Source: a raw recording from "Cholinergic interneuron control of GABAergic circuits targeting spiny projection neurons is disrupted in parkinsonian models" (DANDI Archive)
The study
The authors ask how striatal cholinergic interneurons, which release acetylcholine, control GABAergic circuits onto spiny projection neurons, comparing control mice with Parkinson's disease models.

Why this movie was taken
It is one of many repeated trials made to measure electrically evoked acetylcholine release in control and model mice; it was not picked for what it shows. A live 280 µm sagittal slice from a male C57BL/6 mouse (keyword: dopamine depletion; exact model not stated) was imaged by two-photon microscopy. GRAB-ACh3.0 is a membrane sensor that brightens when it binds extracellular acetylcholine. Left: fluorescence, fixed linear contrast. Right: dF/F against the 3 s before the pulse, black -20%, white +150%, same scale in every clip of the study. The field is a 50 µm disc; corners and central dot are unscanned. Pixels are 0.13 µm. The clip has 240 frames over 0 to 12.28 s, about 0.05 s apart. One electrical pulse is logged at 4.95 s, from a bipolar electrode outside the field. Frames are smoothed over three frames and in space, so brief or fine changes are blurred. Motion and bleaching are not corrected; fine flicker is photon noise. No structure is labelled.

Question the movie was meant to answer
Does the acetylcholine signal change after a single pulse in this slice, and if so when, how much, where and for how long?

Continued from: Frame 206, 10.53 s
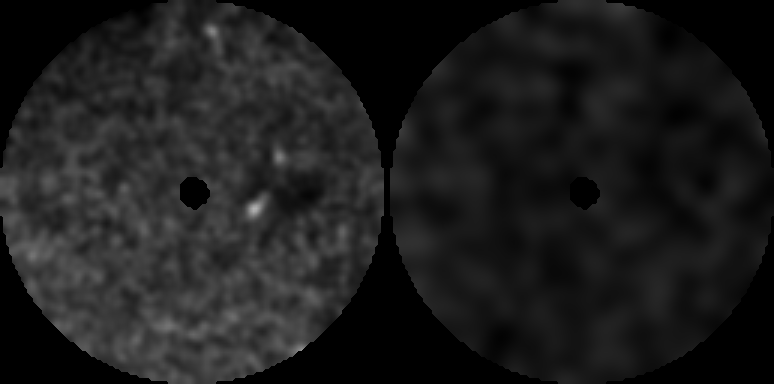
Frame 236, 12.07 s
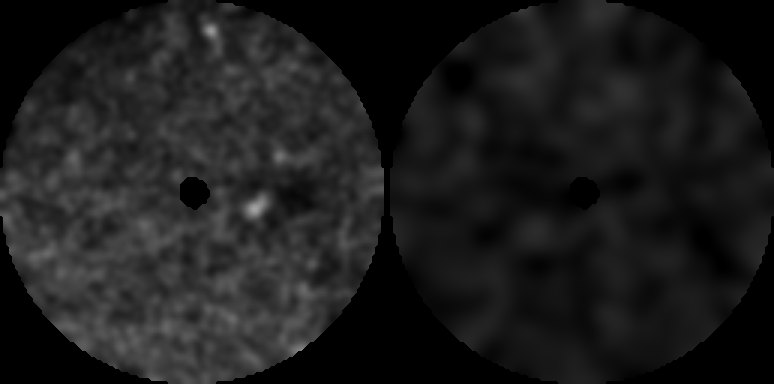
The striatal neuropil stays at rest to the end of this interval, 7 s after the pulse, and the cholinergic axons produce no further field-wide release that the sensor can detect. GRAB-ACh3.0 stays about 4-5% below its reference level. Because the signal was already declining slowly before the pulse, and control slices of the study decline similarly, bleaching is the likelier cause; a small fall in ambient acetylcholine is not excluded. Dark patches beside the centre and near the rim come and go between frames, as noise would.

In this slice, then, one pulse evoked one broad acetylcholine signal that peaked at about 136% within 0.1 s and lost most of its size within a second, with a time constant of 0.25-0.3 s. Clearance and sensor unbinding both lie within that time course. Regional differences mostly followed scan timing and fixed structures whose light responds poorly. Whether dopamine depletion altered the release cannot be judged from this trial alone; that needs matched control slices.

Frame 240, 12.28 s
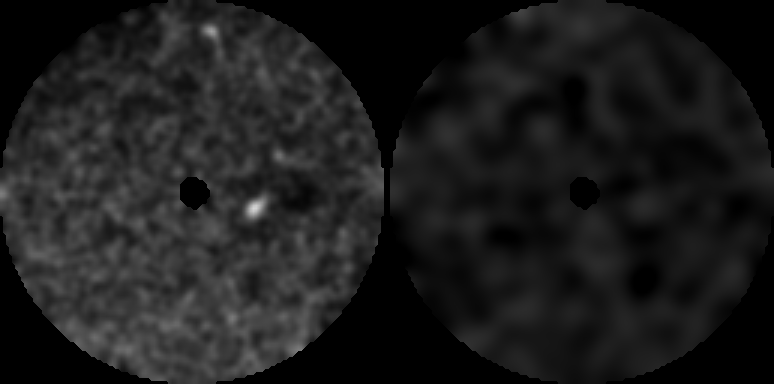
The striatal neuropil ends the recording at rest, and the cholinergic axons produce no further field-wide release through 7.3 s after the pulse. GRAB-ACh3.0 ends about 5-6% below its reference level. Its mottling coarsens in the very last frame, with several darker patches at once, probably because smoothing has fewer frames to average at the clip's end, not because acetylcholine fell at those sites.

The compact spot beside the sensor-poor patch brightens by 10-20% in the last two frames, in raw and relative signal alike, while the neuropil around it does not. Since it barely responded to the large evoked release, local acetylcholine is an unlikely cause; noise or a slight focal shift in a probably autofluorescent body fits better. The shortfall below reference never recovers and lies near the slow decline already present before the pulse, so bleaching is its likeliest cause, though a small lasting drop in ambient acetylcholine is not excluded.

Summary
Striatal cholinergic interneurons, though few, spread dense axons among spiny projection neuron dendrites. GRAB-ACh3.0 reports acetylcholine reaching sensor-bearing membranes. From 0 to 4.83 s the neuropil showed no clear release, only a slow decline of under 1% per second after a faster fall in the first second. Around the 4.95 s pulse, the cholinergic axons released together. The sensor rose first in the inner neuropil (4.88-4.93 s), then at the rim, and the whole field averaged 136% above baseline at 5.04 s. The rim lagged on both rise and fall, as in other slices of the study, so an inward spiral scan explains the pattern better than diffusion from the centre.

The signal halved by about 5.3 s, was 6-7% at 5.91 s and within 3% of baseline by 6.2 s, with a time constant of 0.25-0.3 s. In other slices, inhibiting acetylcholinesterase prolongs this sensor's signal (PMC13449880), so clearance probably helps to set the decay; sensor unbinding may contribute, and the movie cannot separate them. No second large release appeared before 12.28 s. The signal ended 5-6% below reference, close to the slow decline already present before the pulse.

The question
Yes: the acetylcholine signal changes clearly after one pulse in this trial. The steady baseline through 4.83 s and the rise at 4.88-5.04 s show timing to within about a frame or two; the apparent early start comes from smoothing. The size is about 136% averaged over the field in raw fluorescence, which is not clipped, although the relative map reaches its ceiling in places. The response covers the whole field, weakened only at a few fixed sites (4.93-5.24 s). Nearly all of it is over within a second, with a remnant of 2-3% to about 6.5 s. Timing, size, extent and duration are answered clearly, but the lifetime of free acetylcholine is not. Four other single trials peaked at 104% (same mouse), 89% (another model mouse), 92% and 67% (control), all by 5.04 s. So few unmatched trials cannot show repeatability or an effect of dopamine depletion.

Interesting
First, two weak sites differ. The area beside the bright spot looks cell-body-sized during the response, about 8 by 10 µm, larger than the 6 µm dark patch at rest, and the spot at its edge could be lipofuscin in a soma. The band opposite is as bright as its surroundings at rest, yet its rounded end rises less than half as much, so it may hold sensor inside a cell or process. Confidence is moderate for autofluorescence of the spot, low for the cell identities. A spectral scan, a z-stack and a neuronal or vessel dye would test this.

Second, release looked broad, with no lasting hotspot. Release sites are estimated to lie about 2 µm from their nearest neighbours (PMC10611775), so smoothing, diffusion and sensor kinetics could hide separate ones. Confidence is moderate that no large hotspot exists. Averaged trials, weaker stimulation and faster line scans would test it.

Third, the field rose about 3% near 8.0 s for about a quarter second, most on one side. It could be a weak spontaneous release or a focal or instrumental fluctuation, since the autofluorescent spot brightened too. Confidence is low. No-pulse trials, a second reference channel and a muscarinic antagonist would separate these and measure bleaching.

